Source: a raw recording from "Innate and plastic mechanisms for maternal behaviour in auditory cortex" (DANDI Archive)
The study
Mouse pups away from the nest emit ultrasonic distress calls, and virgin females can learn to retrieve them while co-housed with a mother and litter. The authors imaged calcium in excitatory or inhibitory neurons of female auditory cortex during tones, pup calls and tempo-morphed calls, to ask what is innate and what depends on experience.

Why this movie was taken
It is one of many recordings in a collection following females across co-housing; nobody chose it for what it shows, so it may be uneventful. This virgin was co-housed, tested for retrieval every 12 hours, and imaged 48 h before her first retrieval. Calls with changed intervals between syllables were played, but sound times are not stored. In vivo two-photon imaging of excitatory neurons, one grey panel: a cell brightens as calcium rises with firing. The indicator is not named. The clip is raw frames 602-835 of 980, at 3.90625 frames per second (0.256 s apart), 0 to 59.14 s. Each frame is a running mean of 3 (0.8 s), slightly smoothed, so brief events are blurred. Contrast is fixed (gamma 0.7). Motion and bleaching are not corrected, so shifts of the tissue or focal plane can also change brightness. No scale; the picture may be rotated or mirrored.

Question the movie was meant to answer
Which excitatory neurons, if any, change their calcium signal while morphed pup calls are played, and when?

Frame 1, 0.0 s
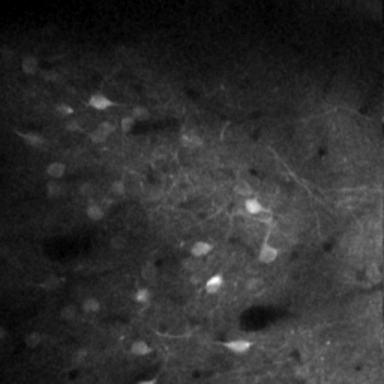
Excitatory neurons of the auditory cortex sit here at their resting or ongoing level of activity, and one frame cannot separate firing from the amount of indicator each cell carries. Normally, sound-driven input from the thalamus and neighbouring cortical cells depolarises these neurons. Spikes then open voltage-gated calcium channels, and the indicator brightens within a fraction of a second and fades more slowly as calcium is cleared. In other work, cortical responses to pup calls are often sparse and sensitive to syllable timing. Changing the intervals therefore asks how tightly this virgin's neurons are tuned to tempo, 48 h before she first retrieves.

Several somata show dim rims around darker centres, as expected when the indicator is kept out of the nucleus, and suggest low calcium. A few stand out, including spindle-shaped cells with tapering processes. The brightest soma, above the large dark vessel, is strongly lit on only one side; it may be active, or two cells may overlap. Evenly filled bright cells could be firing, or heavily expressing with indicator in the nucleus. Fine dendrites and axons form the diffuse neuropil, while blood vessels, which lack indicator, leave dark gaps. Only a rise and decay confined to individual cells would reveal activity.

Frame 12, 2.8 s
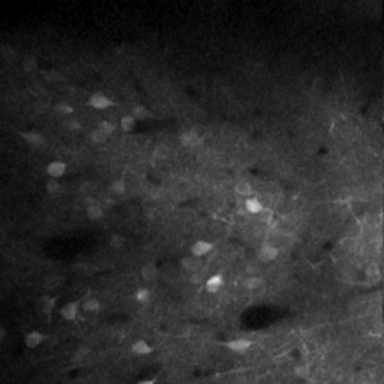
One excitatory neuron on the far left, well above the left-hand dark vessel, very probably fires early in this interval. Its rim brightens almost twofold within the first second while its centre stays darker and its immediate neighbours change little, as expected when calcium rises in cytoplasm and the indicator is kept out of the nucleus. The soma is still raised, and now more evenly filled, at 2.8 s. Whether a call drove it is unknown.

Most of the other change looks like calcium clearing from firing before the clip began. The soma below and right of the bright cell right of centre dims, and its rising process fades with it; the spindle cell at the lower edge and the brightest, split soma each lose roughly a fifth or more. Heavy expression alone therefore doesn't explain the split soma. Vessels and ring-like somata keep their place and outlines, so the neurites that come and go are probably dendritic or axonal calcium events rather than a sliding focal plane.

From about 1.8 s a tapered lower-left cell nearly doubles in brightness with its processes, and a far lower-left soma starts to rise; both probably fired.

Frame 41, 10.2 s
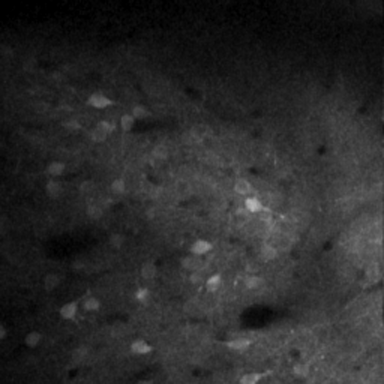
One excitatory neuron at the lower edge, below and slightly left of the large right-hand vessel, very probably fires strongly, likely a burst. From 6.6 s its soma and a branching dendrite brighten together, peaking near 7.4-7.7 s; by 9.0 s the dendrite has largely faded, while the soma stays visible at 10.2 s. Action potentials that travel back into the dendrite and open calcium channels there would produce this, and thin dendrites usually clear calcium faster than the soma.

Two other neurons probably fire as well. The far lower-left soma peaks near 3.6 s and then decays smoothly. At 6.1-7.2 s a faint soma above and right of the bright cell right of centre rises by about half, and a thin arching process lights from it, so this is probably one cell with its dendrites.

The far-left neuron dims over several seconds, which fits calcium clearance after its earlier activity. A tapered lower-left cell fades by 7.7 s and brightens again from 9.0 s, so it probably fired twice. The split bright soma keeps dimming to about half its starting level. The firing looks sparse and staggered, and its link to calls is unknown.

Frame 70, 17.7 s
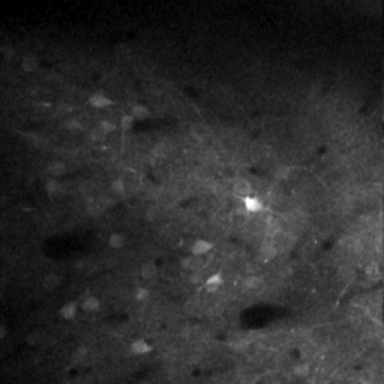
One excitatory neuron, the bright soma right of centre beside a ring-shaped neighbour, very probably fires a strong burst between 15.1 and 16.6 s. It stays near its earlier level until 15.1 s, then its soma and several dendrites light together while the neighbour barely changes. By 17.7 s the dendrites have dimmed but the soma remains bright, again suggesting faster clearance in thin processes. A long neurite to its right lights in the same second and is nearly gone by 17.7 s; it may be this cell's branch or a co-active cell's.

The split soma also brightens from about 16 s. Its upper lobe rises most, but its lower lobe rises in parallel across a darker band, which fits one cell whose nucleus excludes the indicator better than two overlapping cells.

Two small left-hand neurons join at 15-16 s: the tapered lower-left cell, and a small round soma beside the left-hand vessel that about doubles.

Earlier, at 13.3-14.3 s, many separate neurite pieces light across the lower right without matching somata. They are probably branches of one or more active neurons outside the plane. Shared input could explain the near-coincident events around 16 s, but a call link remains untestable here.

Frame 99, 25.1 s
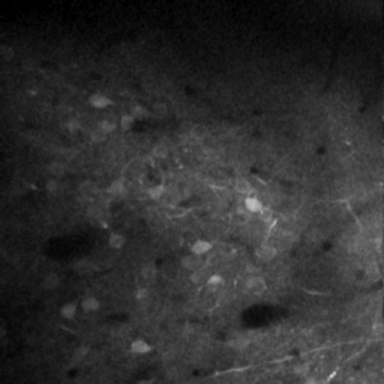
The neuron right of centre is clearing calcium after its burst. Its dendrites have mostly dimmed by 18.9 s, while its soma fades steadily over the next six seconds and is still above its neighbours at 25.1 s. So slow a decay suggests a large calcium load, perhaps prolonged by a few later spikes. The split soma declines in parallel, returning close to its level before the rise.

Meanwhile other neurons' processes take over. A branching neurite below the split soma lights at 20.2 s and is nearly gone by 23.8 s. Around 22.5 s several unconnected processes rise together: short segments below the bursting neuron, a forked fibre to its right, and a long neurite along the lower edge, joined by a second at 23.8 s. A tapered lower-left cell brightens with its processes at 22.5 s and then fades, so it probably fired.

By 25.1 s fine neurites and one soma beside a small central vessel have brightened. Somata and vessels hold position, favouring calcium over focal shift. Shared input, possibly sound, could explain the 22.5 s cluster, but so could chance.

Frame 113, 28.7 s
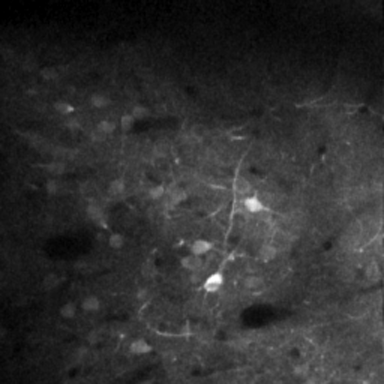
Several excitatory neurons fire within about three seconds. On the left, four cells brighten first: the tapered soma beside the small central vessel about doubles by 26.1 s, a small round soma and a ring-like soma near the left-hand vessel rise with it, and a pointed upper-left soma more than doubles between 26.1 and 27.9 s. A thin vertical process in the lower field also lights by 26.9 s. These events are modest, so probably a few spikes each.

The neuron right of centre, still clearing calcium, then brightens sharply, peaking near 27 s with its short dendrites, and declines slowly; this is very probably a burst. The split soma responds in two steps. Its soma rises modestly with a nearby oblique dendrite at 26.4-26.9 s and eases slightly at 27.4 s. It then brightens strongly at 28.2-28.7 s as a long branch extending past the first neuron lights along most of its length. A larger burst probably carried spikes and calcium entry farther into the dendritic tree, although a crossing fibre from another cell isn't excluded.

The long lower-edge neurite fades meanwhile. Such clustering could reflect shared input, but each neuron peaks at its own time, and no call can be assigned.

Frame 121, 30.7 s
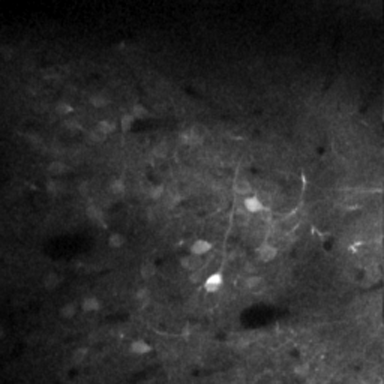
The split soma's neuron is clearing calcium from its long branch faster than from its cell body. The branch is brightest at about 28.7-28.9 s, its small side branches near the base are mostly gone by 30.0 s, and the main shaft dims through 30.7 s while the soma stays intense. The shaft runs into the soma, so it is probably this cell's main, perhaps apical, dendrite, and a crossing fibre is now less likely. The neuron right of centre declines only slightly.

A new neuron joins at 30.5 s: the dim soma below and right of that neuron brightens with a thin process rising from it, probably a modest burst invading its dendrite.

From 29.4 s, several processes farther right also light. A curved neurite reaching toward the neuron right of centre keeps brightening to 30.7 s, yet that soma does not rise, so another cell or a local dendritic event is likelier than its own burst. A horizontal fibre peaks around 29.4-29.7 s and fades. This clustering could reflect shared input, but no call can be assigned.

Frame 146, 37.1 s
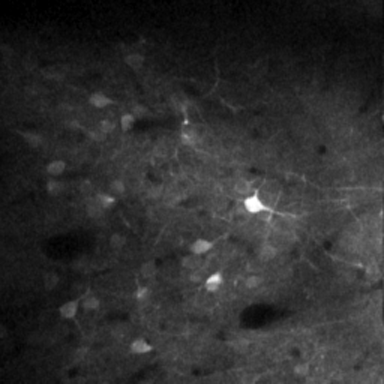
The neuron right of centre very probably fires another strong burst, between 36.4 and 37.1 s. It holds a slowly falling plateau until then, after which its soma and several dendrites brighten together. Its bursts now fall near 16, 27 and 37 s, a spacing that could reflect repeated input, but three events without sound times can't show it.

The split soma clears calcium until about 35 s, its long dendrite almost gone by 32.8 s. Both of its lobes then rise again by about 15% near 36.4 s, so it probably fires a few more spikes.

Several other neurons probably fire in turn. A tapered upper-left soma rises by 32.8 s and decays slowly, and a rounded soma below it about doubles, peaking near 34.6 s. From 34.6 s a point at the right end of the upper dark vessel lights with branches above and below it and roughly triples by 37 s, probably a dendrite crossing the plane. At about 36 s the soma at that vessel's left end brightens briefly with a descending process. Two lower-left somata start to brighten by 37.1 s.

An oblique neurite beside the bursting neuron lights from 33.8 s without that soma rising, so it probably belongs to another cell. Activity is recruiting more neurons, but staggered rather than synchronous.

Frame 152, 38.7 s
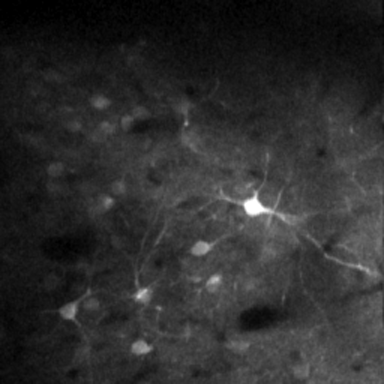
The neuron right of centre keeps a high calcium load after its burst, and more of its dendritic tree lights. A leftward dendrite appears by 37.9 s, the upward one lengthens, and a thick process toward the lower right is bright from 37.4 s onward. That process lines up with the cell's right-hand dendrite and is probably its continuation. Calcium entry driven by back-propagating spikes would light these branches.

Two lower-left neurons very probably fire. A small soma about triples between 37.1 s and 38.7 s, with two long processes rising from it, and its tapered neighbour also rises severalfold with its processes. A rounded soma below them gains about a third. The round soma next to the tapered cell stays flat, so movement can't explain these rises.

The split soma loses about a third of its brightness, and several upper-left cells also dim, which fits clearance.

The tissue does move: somata shift together by about a tenth of a soma's width, and some ring-like somata briefly lose contrast. A slight focal change may therefore help reveal thin dendrites, but vessels keep their outlines, so calcium probably explains most of the change.

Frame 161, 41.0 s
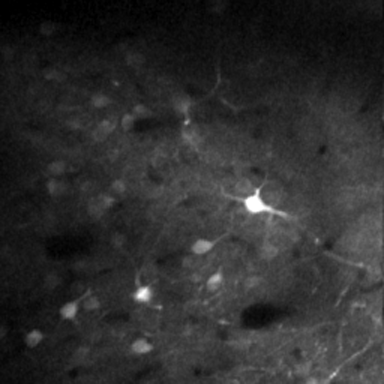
The far lower-left soma very probably fires. It brightens about fivefold from 39.5 s to 41.0 s while the somata around it hold steady, and the same cell made a similar rise and slow decay near 3-4 s, so it is active rather than newly in focus.

The small lower-left soma very probably keeps firing: it gains about half again by 40 s and stays intense to 41.0 s. Its tapered neighbour rises by about a third to 39.9 s and then eases. The small soma's two long ascending processes fade mostly after 40.5 s, which fits faster calcium clearance in thin dendrites.

The neuron right of centre stays saturated at the soma, but its outer branches retreat and the long lower-right process dims sharply by 41.0 s, as expected if calcium is clearing from the dendrites first. The process crossing the plane at the upper vessel's right end brightens a second time, near 40.7 s, with a curved branch above it.

The tissue is still shifting sideways slightly. A cluster of neurites lights at the lower right by 41.0 s, including a bright oblique one, while the vessels there keep their shape. They are probably active processes, although the shift may help show them.

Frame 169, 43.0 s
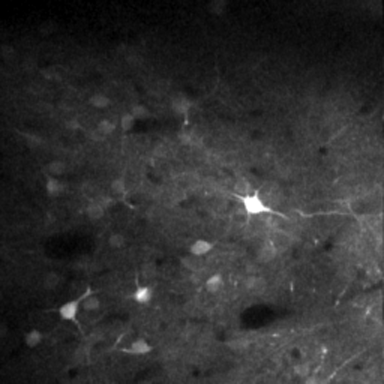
The tapered lower-left neuron very probably fires a burst. Its soma starts to brighten around 42.2 s, and by 42.8 s an ascending dendrite and thinner processes to the left and below have lit with it. The round soma beside it stays flat and the far lower-left soma keeps decaying, so calcium entry during back-propagating spikes explains this. The small bright soma to its right stays high but eases slightly.

The neuron right of centre probably fires again. Its soma is saturated, but the signal hugging its edge, which had been easing, climbs again from about 42.2 s, short dendrites appear around it, and a long branching neurite lights to its right. The same neurite lit with this cell's burst near 16 s. A gap still separates the two, so it may be this neuron's branch or a regularly co-active cell's.

The long lower-right process goes on fading, as does the process of the cell below left of this neuron, consistent with clearance. The rounded soma near the lower edge gains a leftward process from 41.7 s with little somatic rise, so firing there is uncertain.

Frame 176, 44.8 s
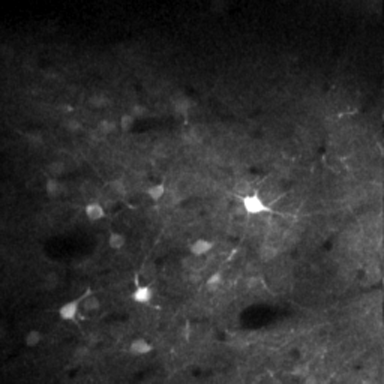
A group of left-hand excitatory neurons very probably fires within about two seconds. The ring-shaped soma just above the right end of the left-hand vessel rises from 43.3 s, plateaus, then rises further at 44.8 s. Its rim outshines its centre, as expected for cytoplasmic calcium around an indicator-poor nucleus, and the two steps suggest separate spike groups. A tapered soma to its upper right more than doubles at 44.5-44.8 s, and a small round soma below it and the pointed upper-left soma begin to rise. Nearby round somata stay steady, so drift is unlikely. The same four cells rose together, more weakly, near 25-28 s, which hints at a common input.

The small lower-left neuron brightens by 44.0 s, with its ascending dendrite and a new process toward the lower right, consistent with back-propagating spikes. Its tapered neighbour's thinner processes fade and its soma dims, suggesting clearance.

Right of centre, the long branching neurite disappears by about 44.5 s as other short processes appear around the saturated neuron and farther right. Shared input, possibly sound, could produce the left-hand cluster, but no call can be assigned.

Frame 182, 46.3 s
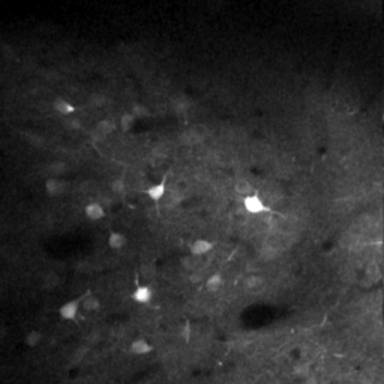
The tapered excitatory neuron at the small central vessel's left end very probably fires a burst. Its soma about doubles between 44.8 and 46.3 s, when it reaches its highest level, while upward, downward and leftward processes light with it. Calcium entry during back-propagating spikes would do this, and the still-bright dendrites suggest firing continues or has only just ended.

A second neuron, the pointed upper-left soma, almost triples by 46.3 s, brightest at its pointed end. That end may be its dendrite base, or just the part of the cell in the plane. The small round soma below the ring-shaped neuron peaks near 45.6 s and begins to fall. A thin neurite between the tapered and upper-left neurons appears from about 45.6 s, but it joins neither visibly.

The ring-shaped neuron peaks near 45.3 s and then dims, consistent with clearance. The small lower-left soma stays bright while its long ascending dendrite fades. Around the saturated neuron and at the upper right, fine processes also fade from about 45.6 s, and the ring-like neighbour stands out again as that neuron's halo shrinks, so clearance is the likelier reading than drift. The staggered onsets don't identify a call.

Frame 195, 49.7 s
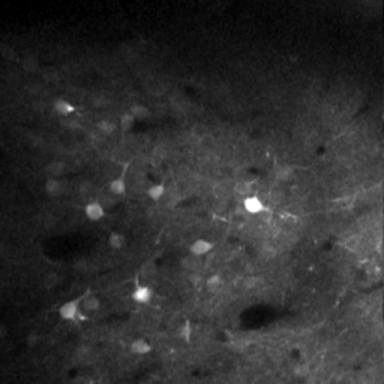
A second wave of left-hand firing follows as the neuron at the small central vessel's left end recovers. That neuron loses its thin processes by 47.4 s and its soma falls to about half its peak by 49.2 s, so its burst had ended near 46 s. Just to its left, a faint soma rises from 48.6 s and about doubles, and by 49.2 s its ascending, forked dendrite lights with it, very probably a burst. The pointed upper-left soma, the ring-shaped neuron and the tapered lower-left neuron all rise again between 48.4 and 49.7 s, each by roughly a third or more, and a short basal process and the thin vertical process in the lower field light too. Shared input, possibly sound, could do this.

Earlier, near 47.6 s, the neuron above and right of the saturated cell fires: its soma nearly doubles and the same arching process that lit near 6-7 s lights again, then mostly fades by 49.2 s. The process leaves this soma, so it is not the saturated cell's dendrite.

The far lower-left soma has decayed smoothly since 41 s and is now almost gone, as expected from calcium clearance. Beaded neurites around the saturated neuron light by 49.7 s.

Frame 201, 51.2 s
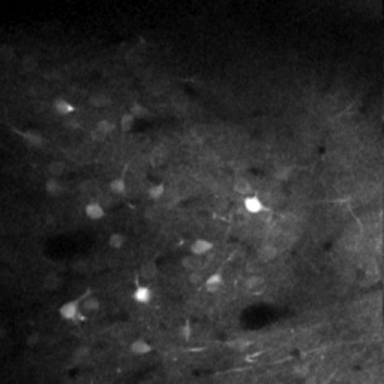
The split neuron above the large right-hand vessel very probably fires a modest burst (I identify it by its position and two-part soma). Both parts of its soma rise from about 50.2 s and are clearly brighter by 50.4-50.9 s, when an oblique dendrite running up from it also lights. By 51.2 s both have eased. Back-propagating spikes would explain soma and dendrite rising together, and the smaller, briefer signal than near 28 s suggests fewer spikes.

Earlier responders are recovering. The beaded right-hand process of the saturated neuron, the forked dendrite that lit at 49.2 s and the long upper branches of the small bright lower-left neuron fade while their somata change less, consistent with faster clearance in thin dendrites.

A far upper-left soma with a tapering process brightens from about 50.2 s and has roughly doubled by 51.2 s, and several fibres light along the lower edge. Vessels and ring-like somata hold their place and brightness, so these are probably newly active cells and processes rather than ones brought into focus.

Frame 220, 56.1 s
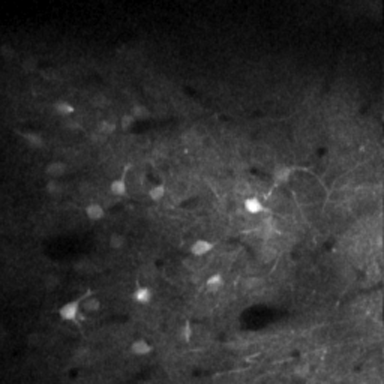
The split neuron fires again near 52.7 s, a second modest event about two seconds after the first: its upper soma rises by about a third and then decays slowly. The rounded far-left soma about doubles at the same moment, peaking near 53 s, and the far upper-left soma with its tapering process peaks just after it.

Near the end, several neurons very probably fire between 54.5 and 56.1 s. On the left, the neuron with the forked ascending dendrite almost doubles by 55.3 s, soma and dendrite together, and remains lit. The tapered lower-left neuron's soma and ascending process strengthen by 54.5-55.6 s, while its small bright neighbour dims as calcium clears. Right of centre, the neuron above and right of the saturated cell fires again from 55.6 s: its soma rises by about two-thirds and the same arching process lights as near 6.5 and 47.6 s, which marks it as one repeatedly active cell. Just below the saturated cell, a blurred soma gains spreading processes, probably a neuron slightly out of the plane.

The saturated soma itself only shrinks and starts to fall below saturation, suggesting slow clearance rather than a new burst. The late clustering could reflect shared input, but no call can be assigned.

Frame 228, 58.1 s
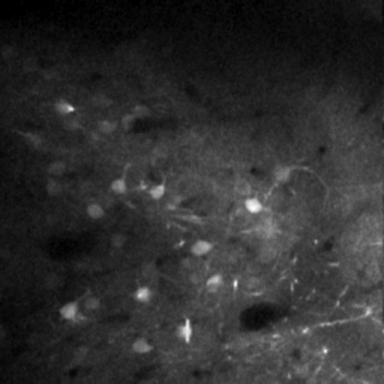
The spindle-shaped excitatory neuron left of the large right-hand vessel very probably fires a burst. Its vertical process starts to brighten near 56 s and has tripled by 57.1 s; a broader soma lights around it and both stay lit, while nearby round somata hold steady. The same vertical process lit only faintly near 27, 45 and 50 s, so this is its largest event so far.

The tapered neuron at the small central vessel doubles by 56.6-56.8 s, and the pointed upper-left soma rises by half at the same time, so three separated neurons rise within about a second. Shared input could do this, but no call can be assigned.

Across the lower right, a long branching neurite strengthens from 56.8 to 58.1 s as many short, scattered pieces light without matching somata. As at 13.8 s, these are probably dendrites of one or more active neurons outside the plane, crossing it obliquely. From 57.9 s a fan of processes lights below the small central vessel, its parent cell unknown.

The tapered lower-left neuron and the forked dendrite dim, consistent with clearance, and the arching neurite eases before strengthening again at 58.1 s. Vessels keep their place, so focal shift probably adds little.

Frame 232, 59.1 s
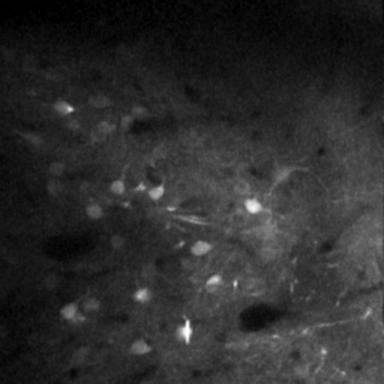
The spindle-shaped neuron fires a second time rather than simply holding its load. After a plateau from 57.1 to 57.9 s, its soma and vertical process climb by almost half to a peak near 58.6 s, when a thin extension also shows at the upper tip, and are still near saturation at 59.1 s.

The tapered neuron at the small central vessel also rises a second time, by nearly half, peaking near 58.6 s, and the fan of processes below it peaks at the same moment and narrows into longer fibres. These may be that neuron's dendrites or another cell's. The arching neuron stays raised until 58.6 s and only then begins to ease.

Other recent responders are recovering. The forked-dendrite neuron, the tapered lower-left neuron and the long branching neurite with its scattered fragments at the lower right fade, consistent with calcium clearance. The vessel near the right edge looks darker again as lit processes crossing it dim.

Over the whole clip, individual neurons fire in sparse, staggered and often repeated bursts. Without sound times, none can be called a response to morphed calls.

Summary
Excitatory neurons of auditory cortex sum thalamic and local input. When they spike, calcium enters the soma and, as spikes travel back, the dendrites. Over this minute, a minority of neurons very probably burst at staggered and often repeated times, while many somata stayed dim. Several cells, including the split neuron, began bright and decayed, probably after firing before the clip. The lower-edge neuron lit with its dendrite near 7.5 s. The neuron right of centre burst near 16, 27 and 37 s and probably 43 s, then decayed slowly. The split neuron fired in two steps at 26-29 s, filling a long dendrite, and more weakly near 16, 36, 50.7 and 52.8 s. An arching neuron fired near 6.5, 47.6 and 56 s. A left-hand group rose modestly at 25-28 s and more strongly at 43-46 s, with a further wave, in partly different cells, at 48-50 s. From 37 s the small and tapered lower-left neurons were also active. The spindle-shaped neuron fired in two steps from 56 to 58.6 s. Dendrites usually dimmed before somata, as reported for indicator signals in other cortical neurons (PMC6974354). The tissue shifted slightly, mainly at 37-42 s, but vessels and ring-like somata held, so most changes are calcium rather than focus.

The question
The movie answers this partly. It shows which excitatory neurons probably changed calcium and when, but not whether morphed calls drove them. The best evidence is a soma and its dendrites brightening together while neighbours hold steady: the neuron right of centre (16.6, 27 and 37 s), the split neuron (28-29 s), the tapered lower-left neuron (43 s), the tapered neuron by the small central vessel (46.3 s), the forked-dendrite neuron (49.4 and 55.3 s), the arching neuron (47.6 and 56 s) and the spindle-shaped neuron (57-58.6 s). Rises cluster near 16, 25-28, 43-46 and 48-50 s. In the tightest 2 s, starting near 24 s, 9 of 27 sampled cells and processes began to rise; independent timing gave a maximum of about 7 typically and 9 or more only occasionally, so shared input is suggested, not shown. Without sound times, neither a call response nor tempo tuning can be claimed, and spontaneous firing remains possible.

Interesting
1. The neuron right of centre bursts three times about 10 s apart, probably again at 43 s, and stays saturated for about 17 s. The signal at its edge halves in about 4 s after 43 s, so repeated bursts with slow clearance in a very bright cell can explain the plateau. It was also bright in another recording of the same field. I am confident of the first three bursts, not of rhythm or cause. Test: align longer recordings to sound times and record spikes from such cells.

2. The split neuron's long dendrite lights strongly in its large event and only faintly in its smaller ones. In visual cortex, somatic events that fail to reach the distal dendrites are attributed to low-frequency spikes (PMC6974354), so a faster burst may carry calcium farther here. Moderately sure, since the soma saturates and its true size is unknown. Test: volumetric imaging of soma and dendrite with measured spike number.

3. A left-hand group (the tapered neuron by the small vessel, the small round, ring-shaped and pointed somata) rises together at 25-28 s and again at 43-46 s, yet the tapered and small round cells stayed almost silent in another recording from this mouse with morphed calls. They may share an input or a network state. Low confidence with two clusters. Test: repeat with logged sound times, pupil and movement tracking, with and without sound.

